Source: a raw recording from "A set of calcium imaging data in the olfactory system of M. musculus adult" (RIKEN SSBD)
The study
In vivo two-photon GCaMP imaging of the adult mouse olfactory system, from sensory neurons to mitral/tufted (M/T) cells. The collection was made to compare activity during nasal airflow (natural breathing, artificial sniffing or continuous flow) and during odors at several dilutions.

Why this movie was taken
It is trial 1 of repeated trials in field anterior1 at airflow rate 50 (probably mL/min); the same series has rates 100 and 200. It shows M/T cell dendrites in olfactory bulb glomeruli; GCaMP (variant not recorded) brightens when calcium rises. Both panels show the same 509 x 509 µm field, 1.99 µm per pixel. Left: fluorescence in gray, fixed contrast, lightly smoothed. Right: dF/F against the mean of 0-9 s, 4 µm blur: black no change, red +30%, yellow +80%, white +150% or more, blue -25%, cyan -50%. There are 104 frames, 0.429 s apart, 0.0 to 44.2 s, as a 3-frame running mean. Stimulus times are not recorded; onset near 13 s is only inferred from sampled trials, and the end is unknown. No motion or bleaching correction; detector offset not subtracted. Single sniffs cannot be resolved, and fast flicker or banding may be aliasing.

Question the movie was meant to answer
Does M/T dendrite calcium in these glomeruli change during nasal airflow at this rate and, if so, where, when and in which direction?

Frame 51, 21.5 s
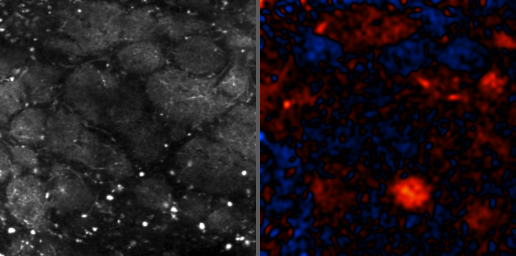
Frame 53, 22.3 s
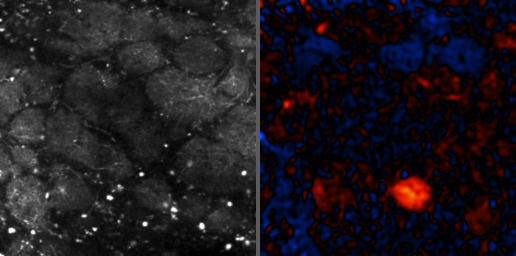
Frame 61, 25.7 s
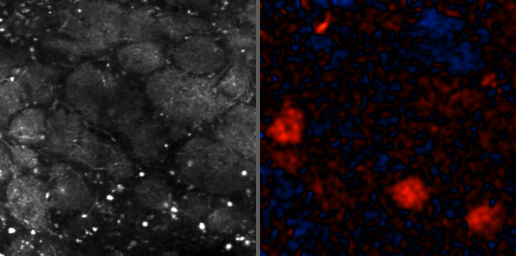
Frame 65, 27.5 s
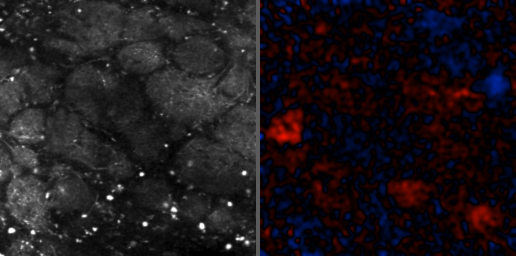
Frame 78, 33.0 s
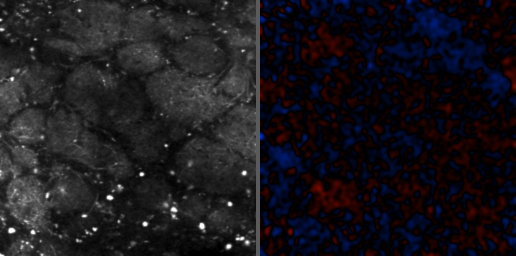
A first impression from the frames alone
Glomerulus nearly silent at onset shows a slow, delayed M/T response from about 24 s. This tuft stays near rest while its neighbours more than double at 13.7-15.0 s. It then builds over more than a second to about +24% at 26.2 s and fades by about 33 s. The earlier notes record the same rise in all six trials examined, so a spontaneous bout is unlikely. An airflow-off response is possible, from sensory input excited by pressure release, release from inhibition, or slow disinhibition. A glomerulus that reports the end of flow rather than its start would be a distinct mechanosensory class. The off time is inferred only.

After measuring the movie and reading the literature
A smell-map glomerulus that answers airflow late
In one mouse, one glomerulus of the olfactory bulb hardly reacts when air starts through the nose but brightens by about 30% some eleven seconds later in 6 of 6 recordings, close to when the air seems to stop, although whether the stop causes it could not be tested.

The tests that would settle this were not possible: no movie varies flow duration, omits the airflow, records the valve or shows the sensory axons. The late response is established; that airflow offset causes it is not.

When air begins to pass through the nose at about 13 s, most of this field lights up. One glomerulus on the left edge brightens only 16-24%, a rise that out-of-focus light from its surroundings can explain, though a small true response is not excluded. About eleven seconds later it has its own response: +31% at 26.2 s in this movie, sharply confined to the glomerulus while the tissue around it does not change.

This occurs in 6 of 6 movies at three flow rates, with half-rise at 24.2-25.1 s and peaks of 27-32%. Of 256 image tiles, only the four covering this glomerulus step up in all six. Cross-trial correlation is 0.83, beyond 5,000 shifted controls. Drift is small, and a three-frame average cannot make an event lasting six seconds or more.

Is it a response to the air stopping? In 2 of 6 movies, at the stronger flows, the other glomeruli stay elevated until about 23 s and then collapse together, which suggests a flow of about ten seconds. The left glomerulus reaches half-rise about one second later. In the four rate-50 movies it rises at the same time, although its neighbours had faded by 18 s. So it is not simply freed when their early burst ends.

Other results point the other way. In 4 of 6 movies it is already up 6-8% before the collapse time, and the fitted start varies from 19.8 to 24.3 s. At rate 50 no end marker was found. A dip during flow, expected if inhibition were being released, is seen in 1 of 6. A fixed, slow delay from onset is therefore a serious rival, at about 35% against 60% for offset. Inhibition, rebound and a mechanical origin are inferred.

The nearest result I opened, PMC13066794, shows seconds-long activity after odor in mouse mitral/tufted glomeruli, anticorrelated with the ON pattern. PMC3578271 shows the needed control, changing stimulus duration, in other bulb neurons. What is left as new is a late response to airflow itself, in one glomerulus of one mouse. The probable source paper, Iwata et al. 2017, could not be read and may show it.

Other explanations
1. Fixed delay of about 11.5 s from flow onset (slow disinhibition, slow adaptation of inhibitory cells, or slow excitation): about 35%. The early creep in 4 of 6 movies favours it; the match to the field collapse in 2 of 6 favours OFF. Flow duration appears the same in the movies that show an end, so these data cannot decide.
2. Sensory neurons excited by pressure release or return of normal air: about 15%, inside the OFF class. No sensory-axon movie of this field was available.
3. Removal of a trace odor or humidity change rather than force: about 5-10%, inside the OFF class. The record gives no control.
4. Spontaneous bout: under 3%. 6 of 6 trials, correlation 0.83. A no-airflow trial was not available.
5. Motion, focus, bleaching or processing artefact: under 3%. Drift is 0.4 px or less, ring change is about 0, and the step is confined to A's 4 tiles of 256. The 3-frame mean correlates frames up to 2 apart (acf 0.76, 0.45, 0.12) and can shift timing by about 0.4 s; it cannot create an event lasting 6 s or more. The baseline choice cannot create a rise from 22 to 26 s. Unsubtracted detector offset makes percentages too small, not too large.

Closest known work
Nearest opened: PMC13066794 (passages read). Mouse mitral/tufted dendrite imaging; odor offset recruits largely different glomeruli, anticorrelated with the ON set and lasting seconds, with rebound of some suppressed glomeruli. Same: cell compartment, sign, seconds-long duration. Differs: odor in a constant airstream. Left as new: a late, possibly offset response to airflow itself, in one glomerulus.
- PMC3578271 (passages read): juxtaglomerular OFF neurons proven by varying odor duration. It has the control missing here; differs in cell type and stimulus.
- PMC13116878 (passages read): airflow drives sensory axons in about 50% of glomeruli, citing earlier work; no offset class in the passages read.
- PMC3027679 (passages read): deodorized nasal flow and rat M/T spontaneous activity; no glomerular offset timing in the passages read.
- PMC8691435 (passages read): honey bee glomeruli excited or inhibited by clean air; another species, no OFF class in the passages read.
- PMC8059884 (passages read): slow, facilitating or prolonged glutamate input to M/T tufts during odor; supports the fixed-delay rival as plausible.

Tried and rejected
- Rise triggered by the end of the neighbours' early activity: rejected. Neighbours end at about 17-18 s at rate 50 and about 24 s at rate 200; A's half-rise stays at 24.2-25.1 s.
- Out-of-focus light as source of the late rise: rejected, ring change about 0.
- A common start time by two-line fit: not found, 19.8-24.3 s.
- End-of-flow marker in rate-50 movies: not found from the field (steepest fall 18.9-27.0 s) or the small right glomerulus (21.9-24.5 s).
- Lower-right glomerulus as a second OFF case: already up 6-16% at 18-23 s in 5 of 6; OFF-like in 1 of 6 (200_2, -4.5% then +18.6%). It exceeds 10% late in all six but fails the step test.
- Lower-centre glomerulus: high late only because its onset response decays slowly; fails the step test.
- Top-left glomerulus: recovers from suppression and overshoots later than A; related at most.

